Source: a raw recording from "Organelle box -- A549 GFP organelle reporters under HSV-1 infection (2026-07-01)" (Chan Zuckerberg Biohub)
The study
Live A549 human lung adenocarcinoma cells, each well carrying one GFP-tagged organelle marker, are left uninfected or given mCherry-tagged herpes simplex virus 1 (HSV-1) at MOI 3 and imaged on a spinning-disk confocal every 3 h.

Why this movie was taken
It is one of 16 fields from infected well B2 with this marker; 9 uninfected fields come from well A2. The collection pairs organelle reporters with label-free, virus and DNA channels; this field was not chosen for what it shows. Top left: GFP-tagged H2BC21, a chromatin marker (maximum projection, which may not span the whole cell depth). Top right: label-free phase reconstructed from brightfield, one plane. Bottom left: the virus's mCherry, which fills infected cells, one plane. Bottom right: Hoechst (DNA), one plane. There are 7 frames, at 0, 3, 6, 9, 12, 15 and 18 h after virus was added; 0.351 µm per pixel. Fluorescence is shown with fixed contrast and gamma 0.7, and the brightest parts can saturate. Bleaching, drift and focus are uncorrected. Cells can move, divide or detach unseen between frames, and fields of one well may overlap.

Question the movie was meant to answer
None is stated for this field; in general, do chromatin, cell shape and viral mCherry signal change over 18 h after virus is added, and if so when and in which cells?

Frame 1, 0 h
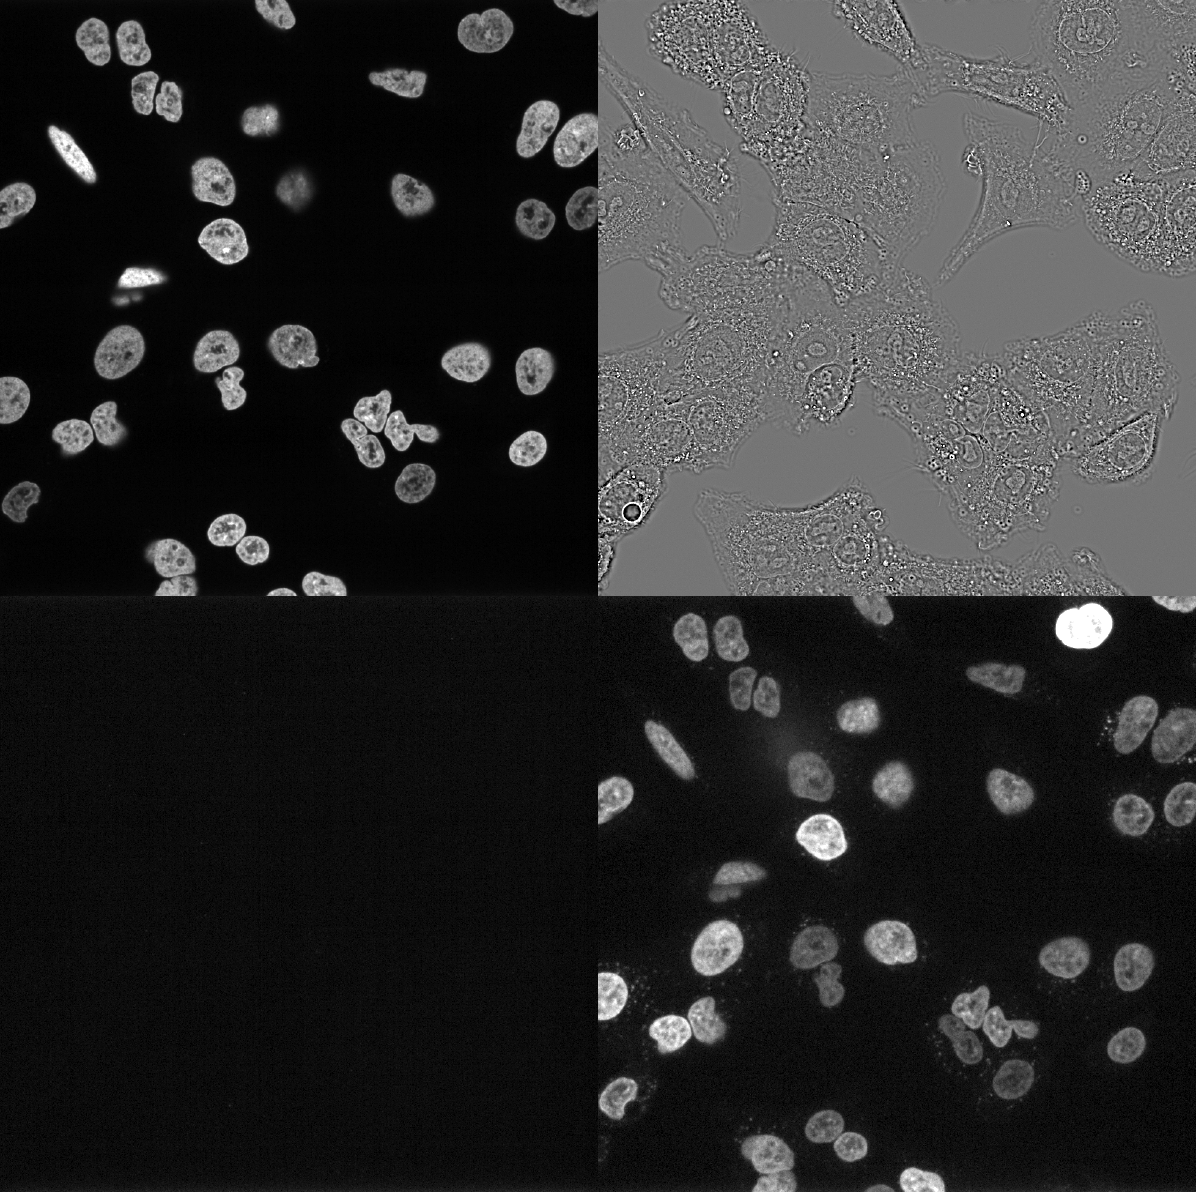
These A549 lung epithelial cancer cells are still in their pre-expression state: HSV-1 has just been added, and no cell yet makes detectable mCherry. The cells lie flat and spread, in patches joined at their edges with open substrate between them, and the label-free view shows granular cytoplasm and nuclei with distinct nucleoli.

H2BC21-GFP is built into nucleosomes, so it maps host chromatin. It is spread through each nucleus as a fine mesh with denser clumps, leaving dark gaps that are probably mostly nucleoli. Hoechst reports DNA and largely matches it. Several nuclei are lobed, paired or accompanied by small fragments; with no virus expression yet, this is best read as the baseline irregularity of an aneuploid line. One nucleus is far brighter in Hoechst but ordinary in H2B, perhaps from greater dye uptake. No clear mitotic figure is visible.

From other work, HSV-1 capsids travel to nuclear pores and release their DNA into the nucleus, where viral replication compartments expand and push host chromatin toward the envelope. At MOI 3, Poisson statistics predict about 95% of cells receive an infectious particle, though unevenly. The experiment can therefore test whether mCherry onset, chromatin displacement and cell rounding occur in the same cells, and in what order.

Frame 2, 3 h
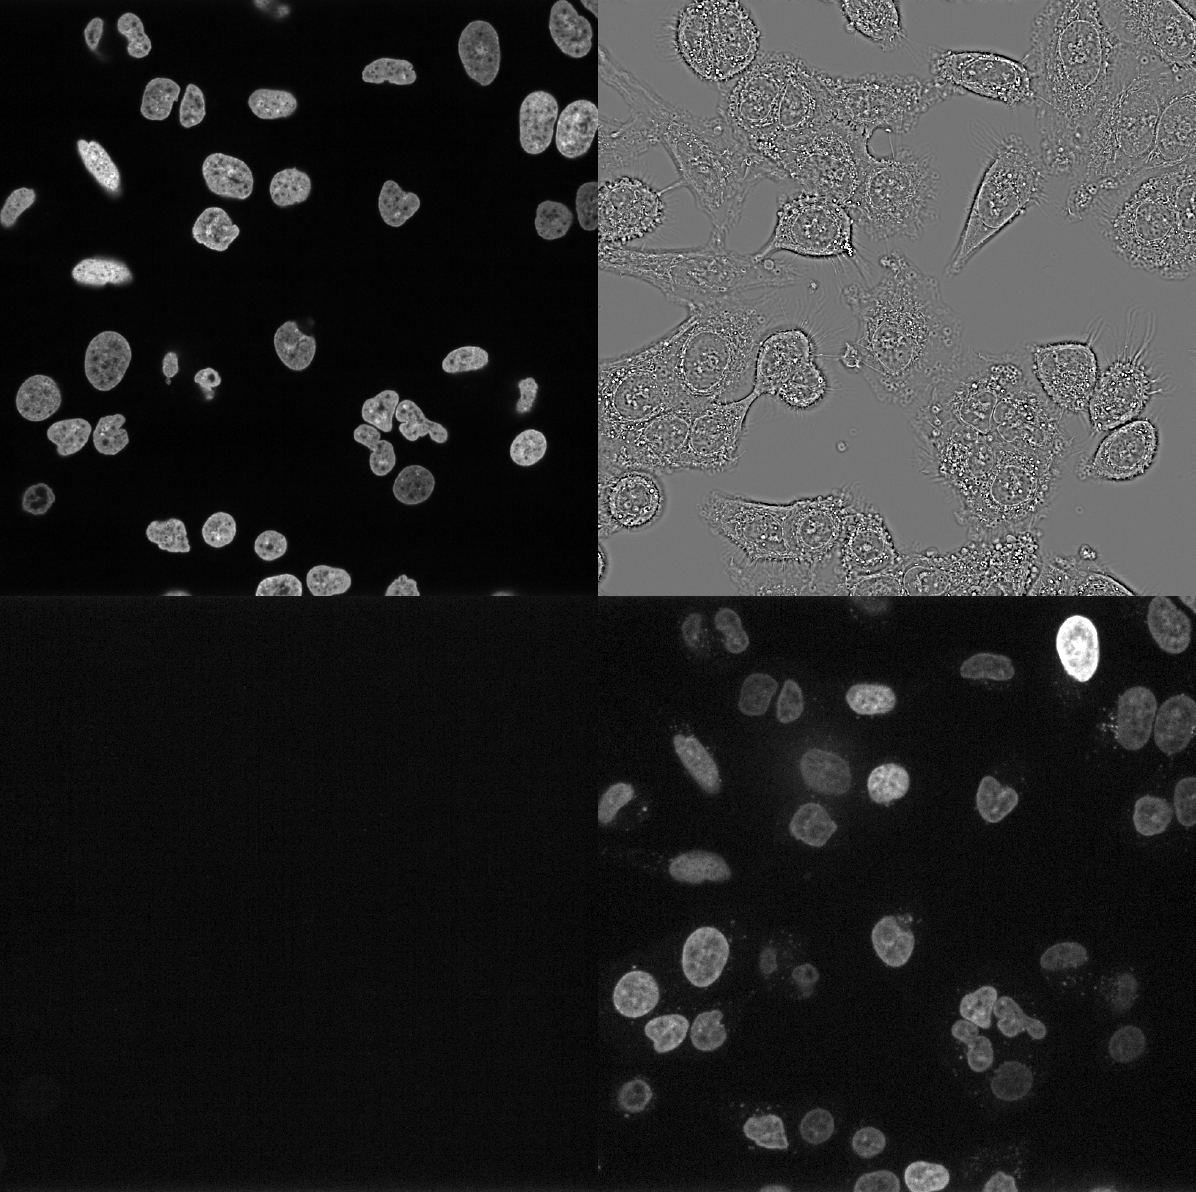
About a dozen cells are pulling in their margins, so the joined sheets are breaking up into compact cells and wider gaps, while the rest stay spread. Thin fibres still fan from several contracted edges, notably near the right side, suggesting that the cell bodies shrink back while some adhesion sites hold. The nuclei of these cells keep interphase chromatin, which argues against mitotic rounding. Two uninfected fields imaged on the same schedule stay flat and spread at 3 h, so routine imaging alone is an unlikely cause. Early virus-driven cytoskeletal and adhesion changes are plausible, although adding the virus inoculum could contribute.

The first mCherry is just detectable in a rounded cell at the lower left, and probably in another beside it cut by the edge of the field. The first cell's H2B and Hoechst now form a rim around a dark centre, consistent with viral replication compartments displacing chromatin, although this cell was already compact and H2B-dim at 0 h. Elsewhere contraction precedes detectable mCherry, and several nuclei show small round chromatin gaps instead of larger irregular ones, perhaps reorganized nucleoli or early viral compartments. Two small nuclear profiles, dim in Hoechst, in a contracted central pair of cells could be shrunken nuclei, or nuclei partly outside the imaged depth.

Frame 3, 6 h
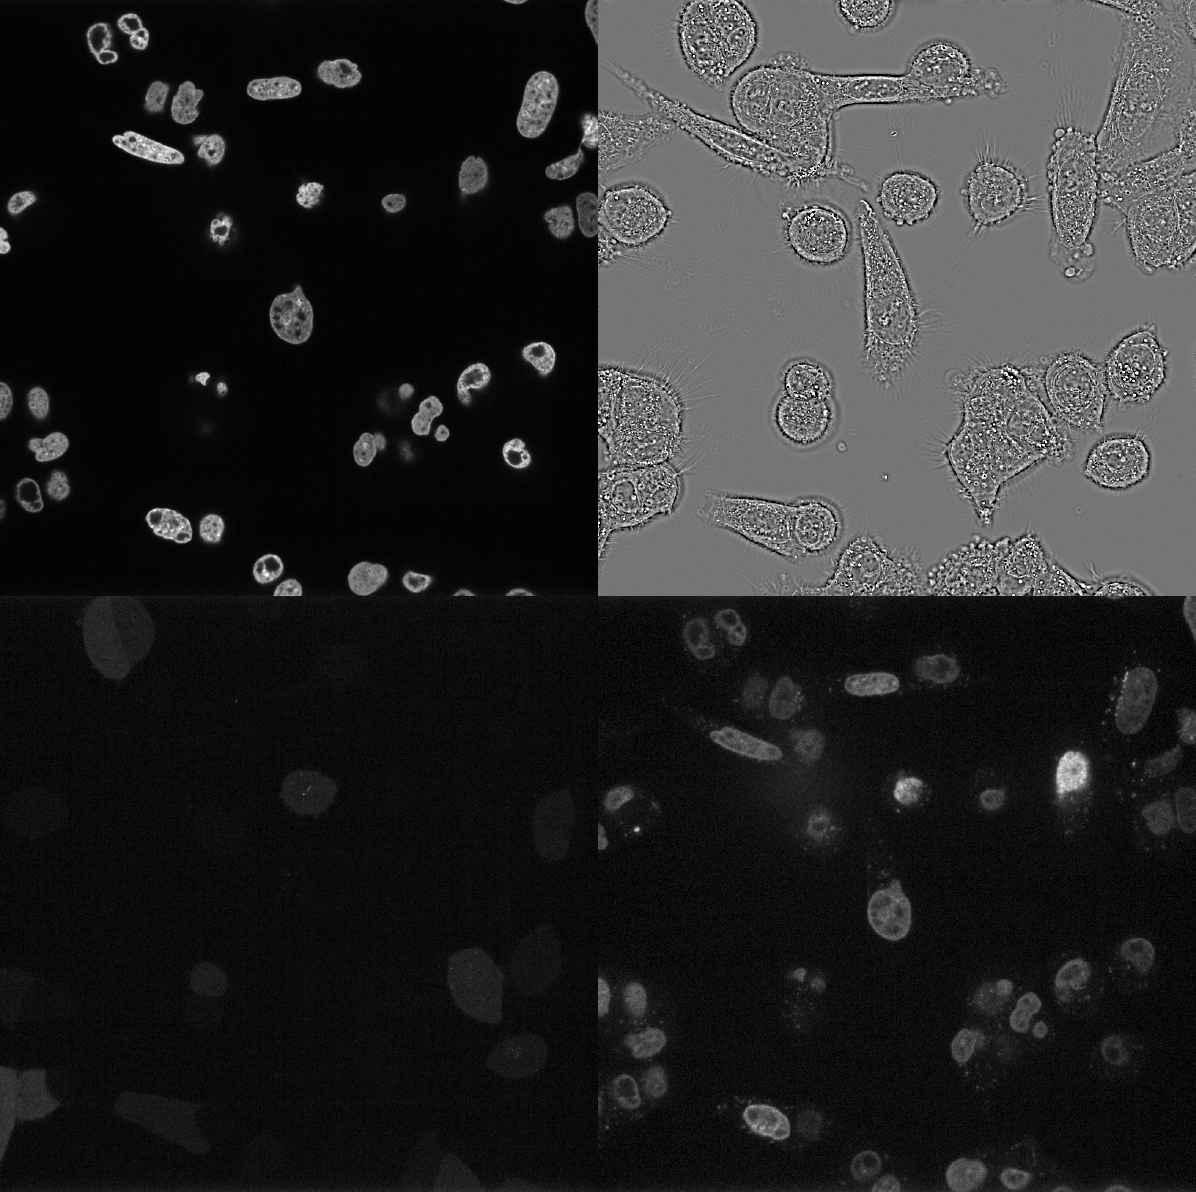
HSV-1 has moved into active gene expression in many of these cells, and their nuclei are being rebuilt around what are probably growing viral replication compartments. mCherry is weak but now detectable in about twenty cells, including most of those that had already contracted at 3 h; several large cells that were still spread then remain negative. In most positive cells, H2BC21 has gathered into rims, crescents and strands around large voids. A cell near the right edge, with an evenly meshed nucleus at 3 h, now shows this change. Hoechst shows matching gaps; viral DNA may be too dilute there to stain strongly.

The match is imperfect. Some contracted cells have clear voids with barely detectable mCherry, while one faintly positive spread cell at the right keeps fairly even chromatin. The spindle-shaped central cell has round gaps but no clear mCherry, so nucleoli remain possible there.

Rounding has spread, leaving retraction fibres. Many nuclear profiles look smaller, with a median area down by about 40% since 3 h, but rounded cells can carry their nuclei out of the imaged depth. In the compact central pair, one cell is clearly mCherry-positive with only small dense pieces of chromatin, and the other is barely positive with just a blur in place of its nucleus. That blur favours nuclei lying partly out of depth over true shrinkage.

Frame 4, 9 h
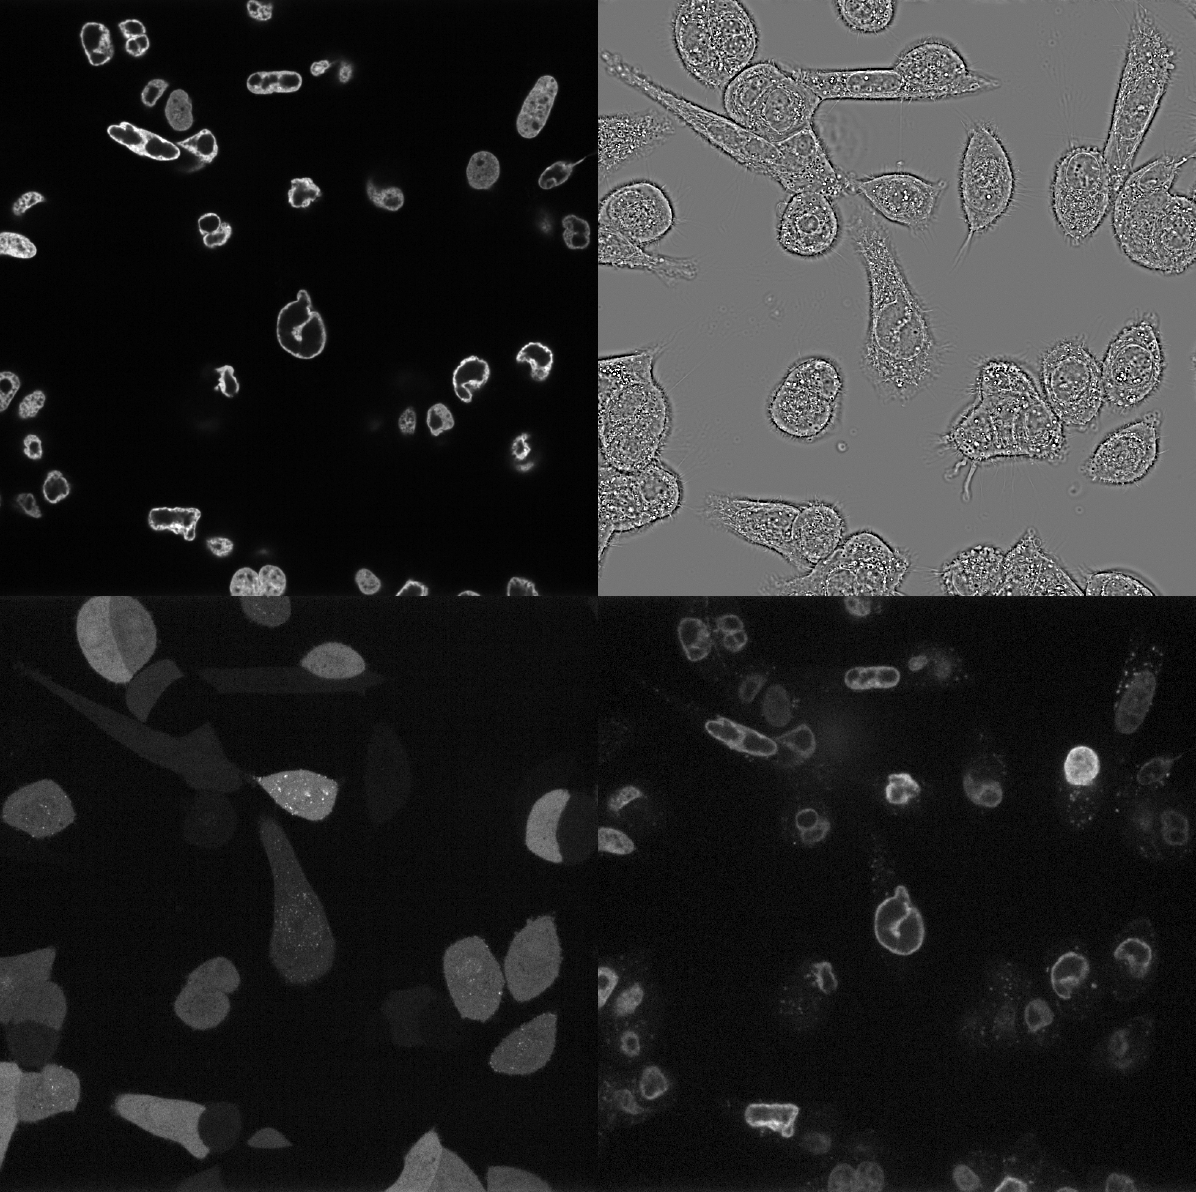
HSV-1 expression has accelerated across most of the culture: mCherry now fills far more cells, its total has risen roughly tenfold since 6 h, and neighbours still differ widely, as expected from unequal virus dose or timing. Bright puncta, strongest in a tapered cell near the centre, could be protein aggregates, vesicles or virus assemblies.

The spindle-shaped central cell resolves its earlier ambiguity. As it turns mCherry-positive, its H2BC21 and Hoechst change from a mesh with round gaps to a thin rim with one inward strand, probably because replication compartments have grown and merged. The nucleus swells as this happens, from about 245 to 320 µm² in cross-section; enlarged infected nuclei are known from other HSV-1 work (PMC5378911). Elongated nuclei near the top become chains of voids while their cells are only dimly mCherry-positive, so chromatin displacement does not require strong reporter signal. The Hoechst-bright cell and its elongated neighbour at upper right lack clear mCherry and keep even chromatin.

Rounding is partly reversible: several compact cells have become tapered. In the central pair both cells are now positive; one shows a chromatin rim, while the other's nucleus is still missing from the imaged depth. A domed, strongly positive cell at the top likewise shows only two small pieces of nucleus, so small profiles in rounded cells need not mean shrunken nuclei.

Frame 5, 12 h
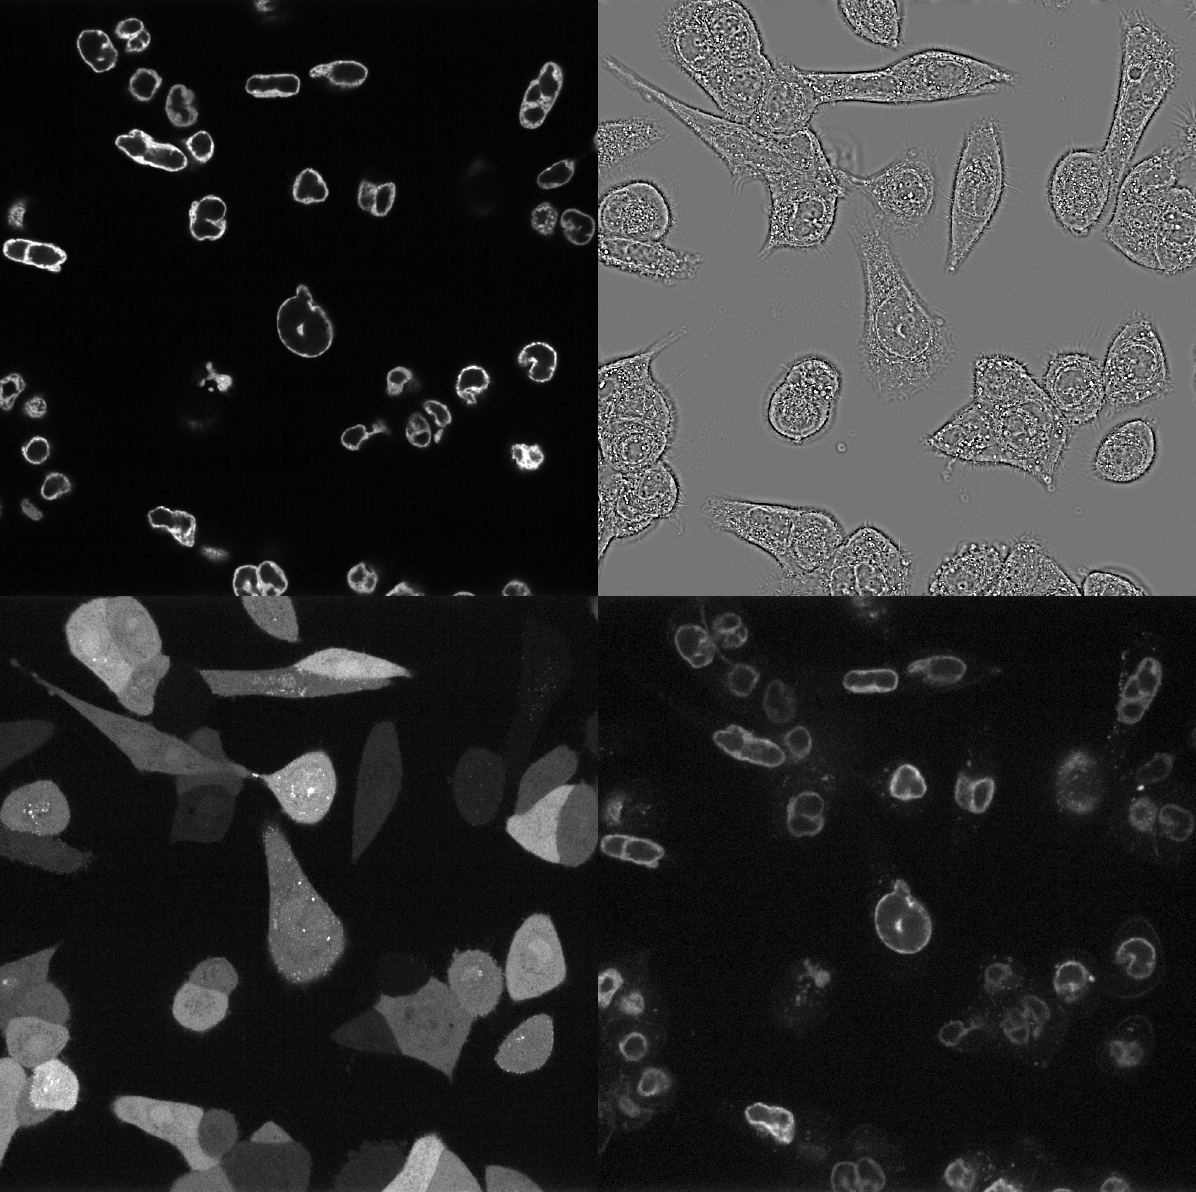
HSV-1 has now overtaken the late-responding cells, so nearly every clearly imaged nucleus is a chromatin shell. The elongated upper-right cell, evenly meshed at 9 h, now has H2BC21 and Hoechst rims around several voids while its mCherry is barely detectable. This supports chromatin displacement preceding strong reporter accumulation. In the large central nucleus, the inward strand has shrunk to an isolated clump, probably as replication compartments merge further.

mCherry rises in most cells and is brighter over the nucleus than the cytoplasm in several. The chromatin-poor interiors are therefore accessible to protein, though nuclear retention or cell thickness could add to this signal. Brighter puncta now cluster near some nuclei.

Several cells keep flattening or elongating, including the formerly domed cell at the top, so infection has not yet caused general detachment. The Hoechst-bright cell becomes faintly mCherry-positive as its nuclear signals blur and fade, probably because its nucleus left the imaged depth, although chromatin loss is possible.

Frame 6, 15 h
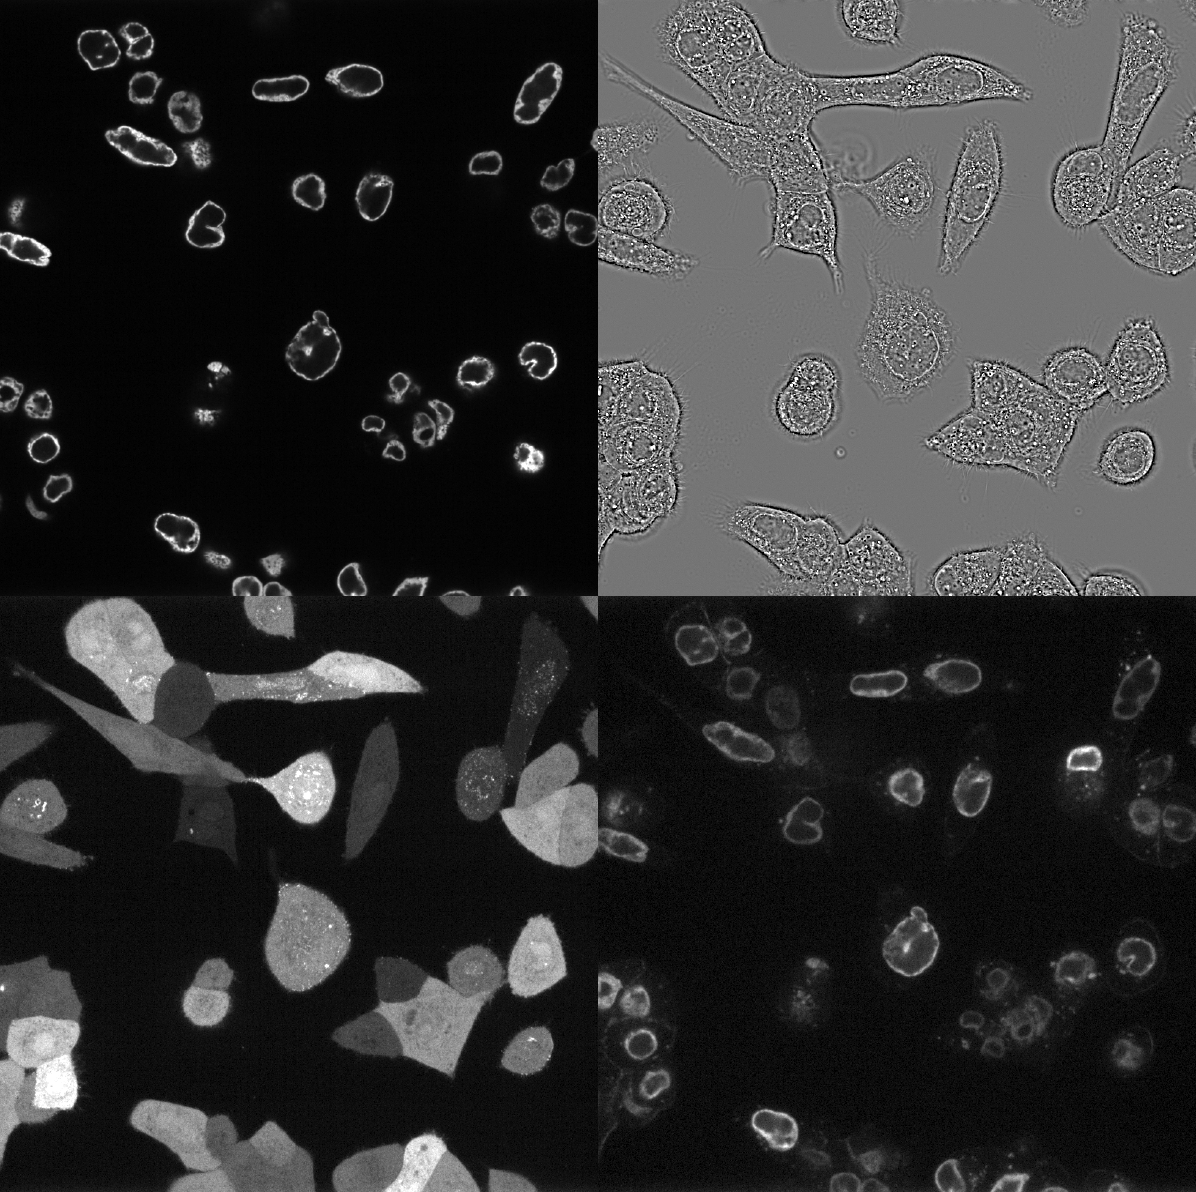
Viral replication compartments are probably still merging in the late-responding nuclei. The elongated upper-right cell's several voids become one large cavity, and the spindle-shaped cell left of it loses the septum between its two chambers; H2BC21 and Hoechst now outline a single, larger shell in each. The central tapered cell withdraws most of its tail and broadens, while one flank of its chromatin rim widens into a net. That flank may be buckling as tension in the cell changes, or the shell may simply be tilted and seen face-on.

mCherry rises moderately overall, by about half since 12 h, and most steeply in the weakest cells, such as the one between the top cluster and the elongated pair, which brightens about ninefold. The two upper-right cells gain many puncta, from about a dozen or fewer each to about 40, some clustered over or beside the nucleus. Their diffuse signal also climbs, about twofold in the elongated cell, which stays dim, and threefold in the Hoechst-bright cell. Golgi-linked virus assembly or lysosomal accumulation could explain the puncta, but no organelle marker tests either.

The Hoechst-bright cell now shows a sharp, compact chromatin rim, so its blurring at 12 h was probably loss of focus, not chromatin loss. Most cells remain attached.

